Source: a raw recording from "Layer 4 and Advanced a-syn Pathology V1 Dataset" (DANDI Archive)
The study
Alpha-synuclein preformed fibrils, which seed Lewy-like aggregates, were injected into mouse primary visual cortex (V1), and neuronal calcium was imaged there in living mice 3-6 months later (layer 4) or 11-13 months later (another line).

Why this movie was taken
It is one of many recordings collected to follow V1 activity; nobody chose it for what it shows, and it may be uneventful. This is a visual stimulation run (DG, read as drifting gratings) 4 months after injection in a live Scnn1a-Cre:GCaMP8s mouse. Whether it received fibrils or was a control is not stated. Two-photon imaging of GCaMP8s, mainly in layer 4 excitatory neurons; it brightens when they fire and does not label aggregates. Left: fluorescence. Right: rise above baseline (dF/F against each pixel's 30th percentile, 0% black to +45% white); fine speckle is noise, embossed edges are tissue motion. Excerpt: raw frames 435-1034 of 1500 at 10 Hz, 4 averaged per frame (0.4 s), 0-59.6 s; clip time 0 is not stimulus onset. Stimulus times and scale are not recorded. Frames were rigidly aligned and smoothed; bleaching was not corrected. The picture may be rotated or mirrored.

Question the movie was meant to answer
Which labelled cells, if any, change in calcium signal during the run, when, and are changes shared or separate?

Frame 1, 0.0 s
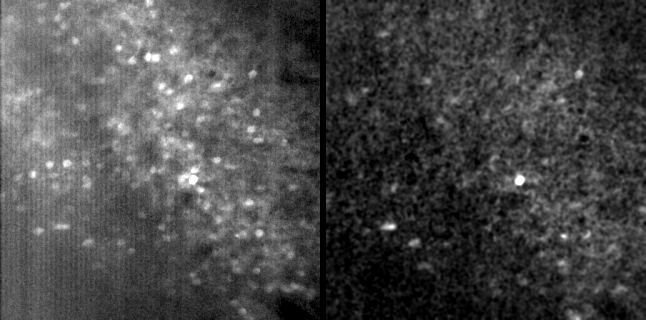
This is layer 4 of mouse primary visual cortex, where Scnn1a-Cre drives GCaMP8s mainly in excitatory neurons. From other work, these cells receive thalamic input carrying retinal signals and pass it to neighbouring layer 4 cells and up to layer 2/3, while local inhibitory neurons, unlabelled here, keep their firing sparse. Spikes open voltage-gated calcium channels, calcium binds GCaMP8s, and the soma brightens quickly, then dims over roughly a second or less as calcium is pumped out. Drifting gratings should recruit cells by preferred orientation and direction; the study asks whether seeded alpha-synuclein alters such activity, though this animal's treatment is unknown.

At this moment somatic activity is sparse but the neuropil, the haze of dendrites and axons, is raised by roughly 9% over the field. Dozens of somata stand out from it, yet only one, in the densest cluster, is strongly above its own baseline, probably from a recent burst of spikes. A few scattered cells, including one elongated profile far from that cluster, are more moderately raised. Many somata that are bright in raw fluorescence, such as a row of three, show no comparable rise, so their brightness probably reflects indicator level or resting calcium. The diffuse rise suggests shared input, but one frame cannot separate a grating response from spontaneous firing.

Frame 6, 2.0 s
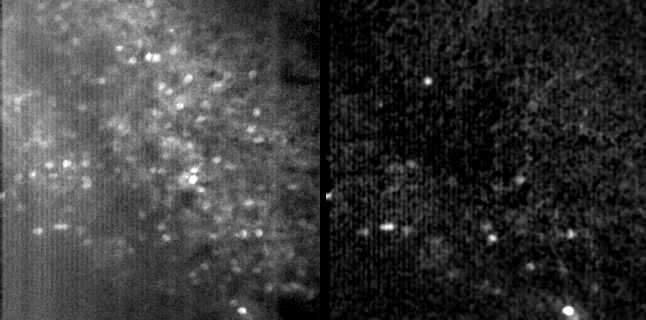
Activity passes from one small set of neurons to another while the broad rise ebbs. The strongly active cell in the dense cluster stays high for about 0.8 s, then falls to less than half by 2.0 s. That plateau suggests continued spiking before calcium was cleared, though tissue motion blurs its later decline. A second soma lights up at 0.8 s and is nearly back to baseline by 2.0 s, and another, far from it, flashes only at 1.2 s; both are compact transients consistent with brief bursts. At 1.6 s two separate cells come on together, while a cell at the field's edge switches on at 1.2 s and stays high. Another soma, faint at 1.6 s, is clear by 2.0 s, and the elongated profile dims, then brightens again.

The neuropil signal roughly halves by 0.8 s and then holds at about 5% above baseline; fading input or a small focus shift could explain it. The staggered onsets fit differently tuned cells or spontaneous firing; without stimulus times these cannot be separated.

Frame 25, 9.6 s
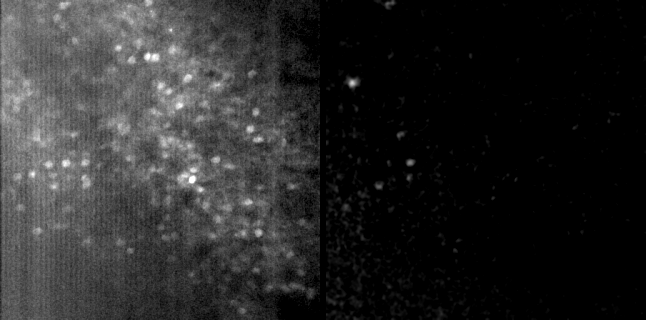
Activity is handed from one sparse group to another, with several brief broader rises between them, near 2.8, 4.0 and 5.6 s and more weakly at 8.8 s. The elongated profile and the cell at the field's edge stay high through 5.6 s, drop by 6.0 s and are near baseline by about 7.2 s. The soma that came on near 1.6-2.0 s also outlasts a single transient and brightens again at 5.6 s, so repeated spiking probably kept these cells' calcium up. At 5.6 s the neuropil brightens along with several separate somata, one very strong since 4.8 s, consistent with shared visual or state-related input, though tissue motion just beforehand could contribute. That strong cell is quiet by 7.2 s, whereas another active at 5.6 s is quiet at 7.2 s and bright again from 7.6 to 8.4 s, suggesting separate bursts.

One cell in the row of somata climbs from 5.6 s, peaks near 8.0 s and fades slowly, and an isolated soma far from the cluster comes on at 8.0 s. By 9.6 s neuropil falls about 6% below baseline, leaving that isolated soma and a few weak cells: shared input probably waned, though a small focus shift could add to so sharp a dimming.

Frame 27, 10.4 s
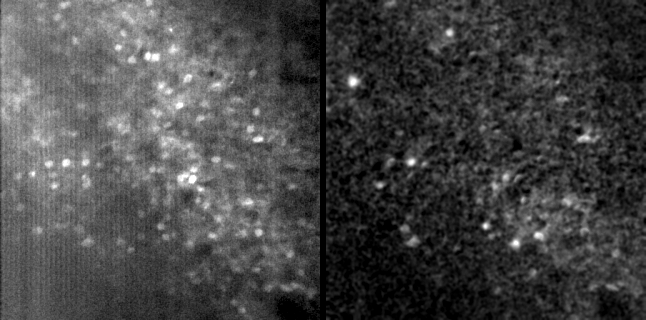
The local network moves from a quiet spell into a shared rise within 0.8 s. Neuropil brightens first, by 10.0 s, most clearly in a patch beside and beyond the dense cluster while few somata there are active. By 10.4 s the rise spans much of the field, and three compact somata bordering that patch light up strongly, along with another far from it. The neuropil pools calcium from many labelled dendrites and axons, so its lead could reflect rising shared input or recurrent activity before these particular cells fire hard enough to show.

Other cells keep their own timing: one isolated soma stays high throughout, one in the row strengthens, and a cell beside that row peaks at 10.0 s and fades. Tissue motion accompanies the rise, and one bright profile with a dark edge may be mostly displacement. The compact somata are better evidence of spiking than the diffuse rise, which a grating response, arousal or a focus shift could explain.

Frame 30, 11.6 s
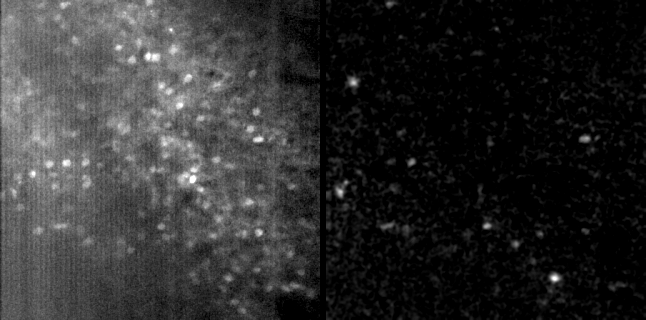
The shared rise collapses within about a second, while individual neurons finish or begin bursts on their own schedules. Neuropil stays raised at 10.8 s, when two more somata near the active trio brighten, then weakens by 11.2 s and falls below baseline by 11.6 s. One member of the trio stays strong through 11.2 s while the other two fade, so spiking probably lasted longer in that cell. The isolated soma and the active cell in the row also decline but remain raised.

As the neuropil dims, another soma beyond the trio climbs from faint at 11.2 s to the strongest signal at 11.6 s, and a small group appears at the field's edge below the row. These late onsets argue that cells can fire without a broad local rise. Waning shared input or inhibition could explain the diffuse fall, but a focus shift could add to it. The dark-edged profile persists after its dark edge fades, so my displacement reading is weakened and it probably carries real calcium signal.

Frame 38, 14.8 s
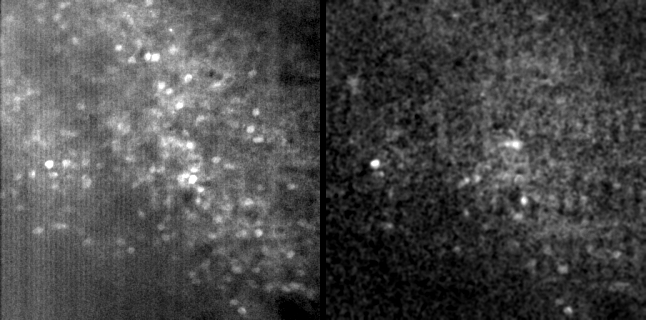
The network falls quiet, then enters another shared rise. The late-firing soma beyond the trio holds through 12.0 s and fades by 12.8 s, while the isolated soma dims slowly. By 13.6 s only weak signals remain, consistent with little spiking as calcium is cleared.

By 14.4 s a soma just beside the dense cluster lights up strongly as the surrounding neuropil begins to rise. By 14.8 s neuropil is raised widely, by about 10%, most around and beyond the cluster; another soma bordering the cluster fires, and a row cell climbs from faint to very bright. That row member differs from the one still weakly active at 11.6 s, so neighbours take part in different episodes, probably through different tuning or recent inputs.

Here a soma is strong while neuropil is only starting to rise, so the earlier neuropil lead is not a fixed order. The strong rises at 10.4 and 14.8 s follow lows at 9.6 and 13.6 s, 4.0 s apart. This hints at repeated gratings, but two such episodes, among several smaller rises, cannot exclude spontaneous or arousal-linked activity.

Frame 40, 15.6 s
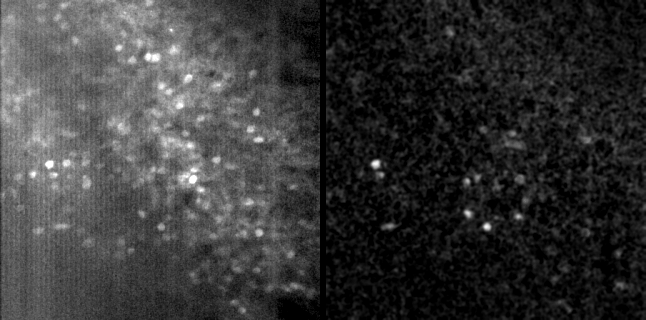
The shared rise breaks up into activity confined to separate neurons. Neuropil weakens by 15.2 s and is down to about a third of its peak by 15.6 s, while a loose set of somata on the near side of and beyond the dense cluster carries on. Two of these, faint at 14.8 s, light up strongly by 15.2 s and stay high, one still climbing, and a close pair nearby also outlasts the neuropil. Somata thus again fire as the diffuse signal falls, as at 11.6 s. Longer integration of recurrent input, or tuning to a later phase of the grating, could delay them; slower calcium clearance in somata could prolong their signal but not start it.

The first-active soma beside the cluster fades, its neighbour flashes at 15.2 s and dims within 0.4 s, and the second bordering soma also declines, consistent with short bursts. The row cell holds its high level, suggesting continued spiking. Focus may contribute to the diffuse dimming, but a uniform loss cannot explain these opposing changes.

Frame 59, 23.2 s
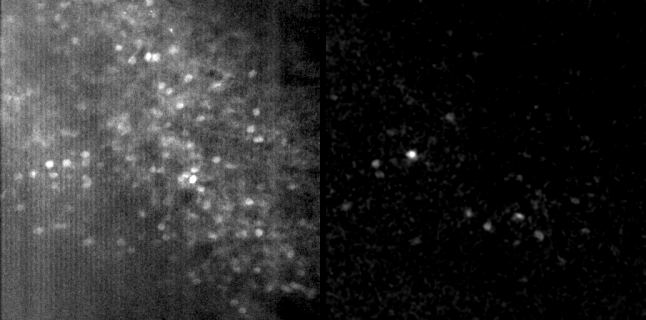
The network dips and then enters a sustained shared rise, and some cells rejoin while others stay out. A smaller rise passes at 16.0-16.4 s, and by 17.6 s neuropil is about 5% below baseline, the late-firing somata beyond the dense cluster have faded and the row cell has dimmed, consistent with calcium clearance as spiking slackens. From 18.8 s neuropil is raised broadly, reaching about 8% at 20.0 s, and the same row cell and two of those somata are bright again. Reactivation of the same cells suggests they share a drive or tuning.

The lows at 9.6, 13.6 and 17.6 s are 4.0 s apart, each followed by a rise at a less fixed delay. This strengthens the case for a repeated stimulus such as gratings, though a rhythmic internal state remains possible.

By 20.8 s raised neuropil is confined mostly around the row, where an adjacent soma and a more distant one are bright, suggesting local activity. After a weak rise near 22.4 s, neuropil is below baseline again at 23.2 s, yet a soma at the end of the row, weak at 22.0 s, is strongly active: again, firing without a broad rise.

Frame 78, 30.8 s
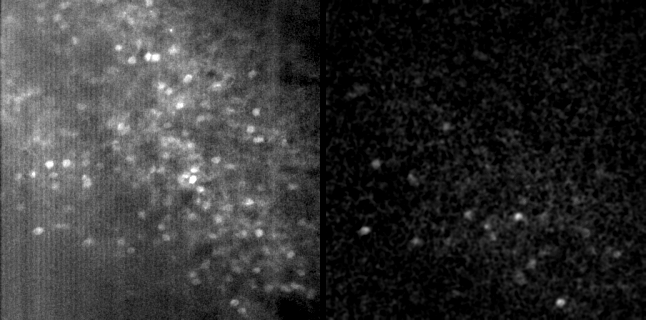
A shared rise at 24.4 s is followed by a smaller one at 26.0 s and another of similar size at 28.0 s, with a few separate neurons carrying activity between them. At 24.4 s neuropil is raised broadly along with several somata in and just beyond the dense cluster, while the row-end soma is already fading. By 25.2 s the diffuse signal has collapsed, yet another soma beyond the cluster has come on; it stays very strong from 26.0 to 28.0 s, through rises and falls of the neuropil, so it probably kept spiking. A patch near the field's edge rises at 27.2 s and is gone by 29.6 s; its blurred outline suggests local neuropil or out-of-focus cells.

At 29.6 s neuropil is about 7% below baseline, the lowest so far, but an isolated soma below the row fires strongly, which a focus-driven dimming cannot explain. By 30.8 s neuropil recovers weakly and a soma active at 23.2 and 24.4 s brightens again.

The lows near 25.2 and 29.6 s stay close to the 4 s spacing of earlier lows, and the rises at 24.4 and 28.0 s fit it too, so a regular stimulus remains a good explanation, with the size of each response varying.

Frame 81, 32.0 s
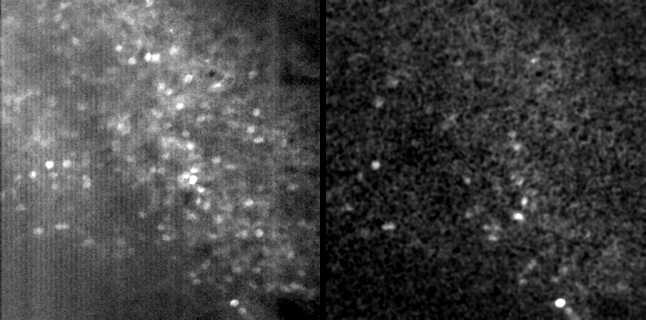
The network gathers into another broad rise, while a few neurons are already firing on their own. A soma at the field's edge, far beyond the dense cluster, climbs from moderate to very strong by 31.2 s and holds through 32.0 s while neuropil around it stays low at first, so it probably kept spiking independently of the shared drive. The isolated soma below the row fades steadily, consistent with calcium clearance, and an elongated profile beside it comes on by 32.0 s.

Neuropil is raised by 31.6 s, most over and beyond the dense cluster, and by 32.0 s across much of the field, to about 8%, when several compact somata stand out around the cluster. As at 10.0 s, pooled dendritic and axonal calcium appears before most of the somatic signals, which fits arriving input or local recurrent activity. In layer 2/3 of mouse V1, neuropil answers moving gratings more reliably than single somata do (PMC5519560), which would also let the diffuse signal show first.

This rise peaks 4.0 s after the one at 28.0 s, in step with the spacing seen before, though arousal could add to its size.

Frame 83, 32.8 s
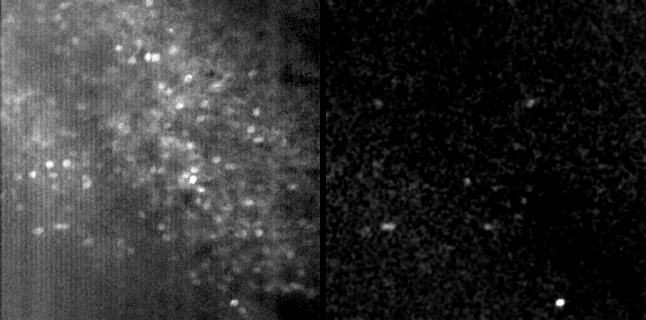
The shared rise ends, and the network settles near baseline with only a few neurons still active. Neuropil stays raised but weaker at 32.4 s, while the compact somata beside the dense cluster are already dimming, so those bursts were brief and their calcium is being cleared. One row soma fades steadily, and its neighbour brightens only at 32.4 s and is almost gone by 32.8 s. The field-edge soma stays very strong and the elongated profile below the row remains raised, which suggests continued spiking in these two outside the shared event.

Between 32.4 and 32.8 s the diffuse signal returns to about baseline, slightly below it around and beyond the cluster and slightly above it near the row. Withdrawn input, possibly sharpened by local inhibition, would let calcium fall this fast; inactive cells keep their sharpness, so a focus change is a lesser explanation. A weak compact soma now visible above the cluster lies where one fired strongly at 0.8 and 4.8 s, so it is probably a small burst, though displacement is possible. The persistent edge soma is safer evidence of activity separate from the population.

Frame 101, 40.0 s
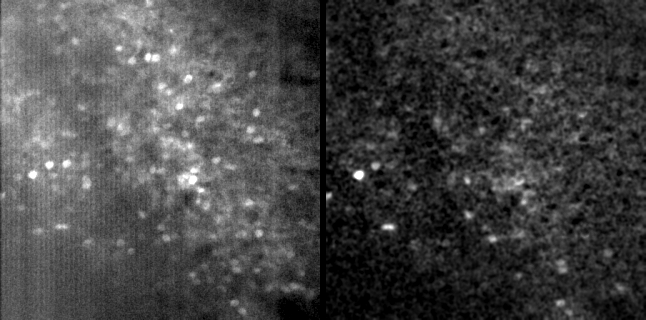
The network passes from separate firing through a deep lull into another broad rise. The field-edge soma fades by 35.2 s, ending its long activity, while a soma just above the dense cluster comes on by 34.0 s, peaks near 34.4 s, stays strong past 36 s and is almost gone by 37.6 s. Neuropil rises only by about 4%, near 35.6 s, so this cell probably fired a sustained burst on drive few neighbours shared.

A row-end soma also lights up by 33.6 s, ebbs by 36.4 s and recovers to nearly its first peak by 40.0 s, probably reflecting renewed spiking; its neighbour stays moderately raised through most of this.

At 37.6 s nearly the whole field falls about 7% below baseline. This low comes 8.0 s after the one at 29.6 s, in keeping with the roughly 4 s cycle, and inactive cells stay sharp through it, so a shared withdrawal of activity is likelier than a loss of focus. Neuropil recovers to about 5% by 38.4 s with some tissue motion and reaches 8% at 40.0 s, most around the cluster, with the elongated profile active again. A grating could drive this; running can raise V1 responses during visual stimulation in layers 2/3 and 4 (PMC5030095), so it may add.

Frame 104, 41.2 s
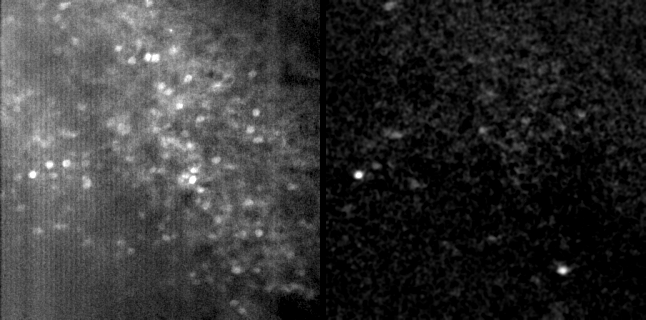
The shared rise ends within about 0.4 s, leaving activity in a few neurons that separate from even their near neighbours. Neuropil falls sharply by 40.4 s, and signals in the dense cluster and the elongated profile fade with it, consistent with withdrawn drive and calcium clearance. A soma below the cluster stays active through 40.8 s and is nearly gone by 41.2 s, so its burst outlasted the broad event only briefly.

The clearest new firing is in a close pair farther beyond the cluster. Both members are weakly raised at 40.4 s; by 40.8 s one is very bright while the other has faded, and the bright one holds at 41.2 s. Different tuning or local inhibition could divide such neighbours. The row-end soma also stays strong, probably through continued spiking.

By 41.2 s neuropil is lowest beyond the cluster but faintly retained on the opposite side; this unevenness could be local quieting or a slight tilt in focus, which might also explain weak profiles newly visible at the edge and near the row.

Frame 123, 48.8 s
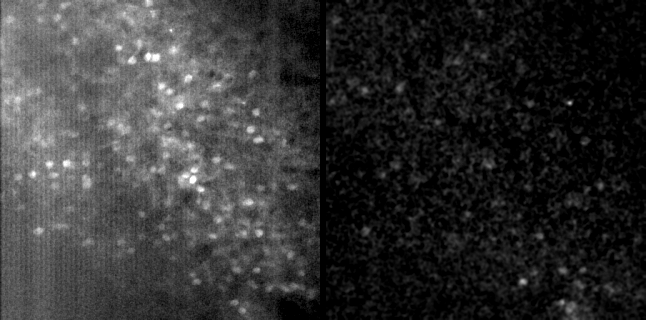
One neuron stays active for seconds while the network around it rises and falls several times. The bright member of the close pair beyond the dense cluster peaks near 42.0 s, stays very strong through 44.8 s, weakens, brightens again near 46.8 s and declines to a faint signal by 48.8 s. That far outlasts clearance after one burst, so it probably kept spiking, and its persistence through the neuropil's swings rules out a field-wide focus change as its cause.

Neuropil rises modestly around and beyond the cluster at 42.4 s, more widely at 43.6 s, and falls about 5% below baseline at 45.6 s, 8.0 s after the low at 37.6 s. A local rise at 46.4 s, with two neighbouring somata just beyond the cluster, then grows into a broad rise of about 7% at 47.2 s, strongest beyond the cluster, and is mostly gone by 47.6 s. Meanwhile the row-end soma fades as an adjacent cell comes on, another case of neighbours firing separately.

Tissue motion at 47.6 s makes several rimmed profiles unreliable, although a field-edge soma that builds from 46.8 s probably carries real signal. By 48.8 s only weak activity remains, consistent with reduced spiking and calcium clearance.

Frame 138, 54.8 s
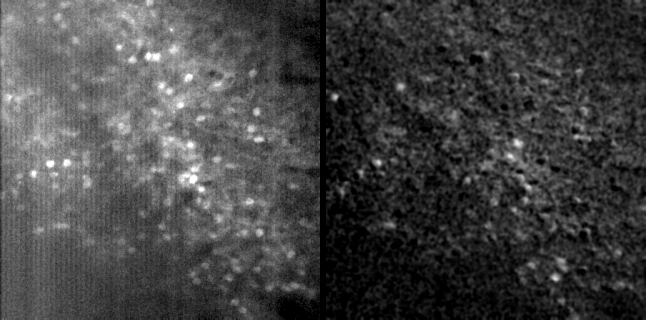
The network drops into a deep lull and then makes two broad rises only about 2.8 s apart, with different neurons prominent in each. At 49.6 s almost the whole field falls about 5% below baseline, 4.0 s after the previous low, while inactive cells stay sharp, so reduced shared activity explains it better than focus. By 50.8 s an isolated soma below the row is briefly raised while neuropil remains low, consistent with a short burst on its own drive.

At 51.6-52.0 s neuropil rises together with compact somata in the dense cluster and others farther beyond it, then collapses by 52.8 s. A far soma, faint at 52.0 s, stands out alone at 53.6 s, again firing while the population is quiet. At 54.8 s neuropil rises again and two neighbouring somata just above the cluster become prominent. One is also clearly brighter in raw fluorescence, supporting real calcium entry despite strong tissue motion. A field-edge soma joins both rises, suggesting shared drive. The lows at 45.6, 49.6 and 53.6 s keep a 4.0 s beat, so the uneven spacing of the rises may mean that responses start at different delays within each cycle; movement or arousal could also shift or add to them.

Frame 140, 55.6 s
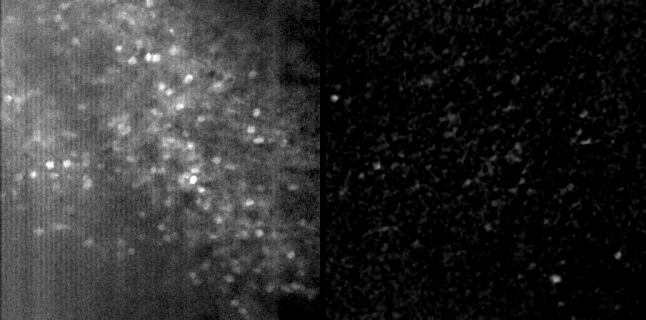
The second of the paired broad rises collapses within 0.4 s, leaving two widely separated neurons as the clearest holdouts. Neuropil is already much lower at 55.2 s and falls below baseline almost everywhere by 55.6 s. The two neighbouring somata just above the dense cluster are nearly gone by 55.2 s, so their bursts were probably brief. However, such a rapid loss amid tissue motion means a focus change may have hastened their dimming.

One soma far beyond the cluster instead stands out most at 55.2 s and remains raised at 55.6 s, while its companions fade. The field-edge soma on the opposite side also stays active. Continued spiking, or slower calcium clearance after stronger bursts, could keep these two elevated, and their survival through the general dimming supports real cell-specific signals. A row soma declines to a weak signal, and another far soma is modestly raised by 55.6 s, possibly firing late as the shared drive ends.

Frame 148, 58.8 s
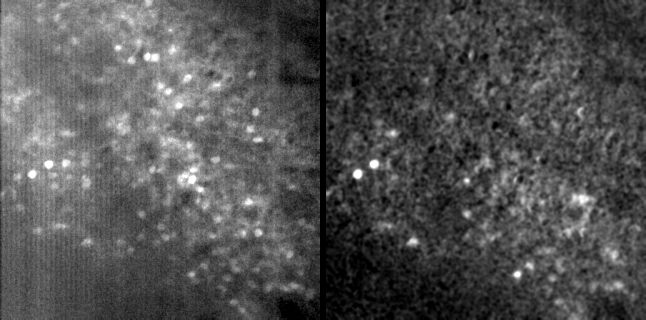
The network makes a small broad rise near 56.4 s, falls into another deep lull and then starts a large new rise, with two adjacent row somata recruited together. The far and field-edge holdouts fade by 56.8 s, while a different far soma flashes during that small rise and is gone by 57.6 s, consistent with a short burst. At 57.6 s neuropil is about 5% below baseline almost everywhere, 4.0 s after the low at 53.6 s, yet a soma just past the row's end stays raised.

By 58.4 s the two row somata are already very strong while neuropil has risen only about 5%. They also brighten in raw fluorescence, so real calcium entry is likely, and their row neighbour shows no comparable rise. Shared input or tuning could pair them, as when both were active near 34-35 s, although each has also fired without the other.

By 58.8 s neuropil reaches about 13%, its highest in the clip so far and strongest beyond the dense cluster, and the earlier flashing soma is active again, probably through renewed spiking. The timing after the low fits the 4 s cycle and so a grating; tissue motion accompanies this growth, so movement or arousal may enlarge it.

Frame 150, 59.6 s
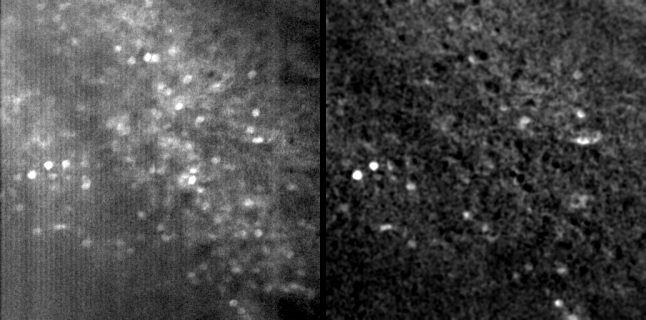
The broad rise eases but does not end: neuropil is still about 9% above baseline at 59.2 and 59.6 s, as strong as most earlier peaks, with separate neurons active on top of it. Beyond the dense cluster it falls to less than half by 59.6 s, and the far soma that had fired again fades with it, so its renewed burst was short; on the opposite side it barely changes. The two row somata stay very strong through 59.6 s while their neighbour rises only about as much as the neuropil. They came on as the rise began and have not faded, so they probably keep spiking on input or tuning they share.

The elongated profile below the row strengthens and a soma at the far edge beyond the cluster comes on, which a uniform focus loss cannot explain. Another elongated profile on the cluster's far side brightens too, but its changing outline and nearby dark spots suggest tissue motion contributes.

Across the clip, cell-specific bursts ride on a shared rhythm of about 4.0 s, seen best in the lows. Repeated gratings are its most likely source, while its varying size leaves room for arousal; none of this speaks to synuclein's effect.

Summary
Layer 4 excitatory neurons in V1 receive thalamic and recurrent input. Spiking lets calcium in, so GCaMP8s brightens, then dims as calcium is cleared; local inhibition normally keeps firing sparse. Two kinds of activity overlapped here. Neuropil, with several somata, rose and fell together on a cycle of about 4.0 s. Its lows mark the beat best: 9.6, 13.6, 17.6, 25.2, 29.6, 34.4, 37.6, 41.6, 45.6, 49.6, 53.6 and 57.6 s. The largest rises, 6-13% above baseline, came near 10.4, 14.8, 20.0, 32.0, 40.0, 47.2, 52.0, 54.8 and 58.8 s, with smaller ones between, so response size and delay varied from cycle to cycle.

Individual neurons also kept their own schedules: a far soma peaked as neuropil fell at 11.6 s, an isolated soma was near its brightest at the 29.6 s low, an edge soma stayed very strong at 31.2-33.6 s, one of a close pair lasted from 40.8 to about 47.6 s, and two row somata were very strong at 58.4-59.6 s. During the lulls inactive cells stayed sharp, so reduced shared activity is likelier than lost focus. Most bright somata showed no large rise at any given moment.

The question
The movie answers this largely. Many labelled cells clearly change, and changes are both shared and separate. The shared part is periodic: a 4.0 s rhythm carries about a quarter of the field's variance and remains in the somata after local neuropil is removed. The same somatic 4.0 s rhythm appears in four other grating runs from this dataset (two of this mouse, two of others) but not in the one spontaneous run compared, so a grating presented every 4 s is its most likely source. Separate activity is clear at 11.6, 29.6 and 37.6 s, when a few somata are strong while the neuropil is dark. Without stimulus times or running and pupil records, single events cannot be assigned to a given grating, and arousal may set their size. With treatment unknown, the movie cannot show any synuclein effect.

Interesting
First, the lows are better timed than the rises. If each cycle pairs a grating with a blank, the low could be the end of the blank or suppression before the next response. I am confident of the period, unsure which phase is the stimulus. Logged stimulus times would settle it. In layer 2/3 of V1, neuropil follows moving gratings more reliably than single cells (PMC5519560), which fits a clearer beat in the diffuse signal.

Second, a row soma and one on the near side of the dense cluster are active together across the clip (correlation about 0.6), though far apart; shared tuning or input could link them. Their matching slow epochs near 15-23 s dominate this, so confidence is moderate. Tuning maps over all 1500 frames would test it.

Third, most somata start as neuropil rises, but a minority start as it falls (11.6, 15.2 s). Delayed recurrent drive, tuning to another stimulus phase or release from inhibition could cause this. Aligning neuropil-corrected traces to the stimulus, with interneuron imaging, could separate these.

Fourth, some somata stay bright across one or two whole cycles while others flash briefly. Prolonged spiking is likely, but slow calcium clearance is possible. Cell-attached recording during imaging would decide, and comparing fibril-injected with control mice could show whether pathology matters.

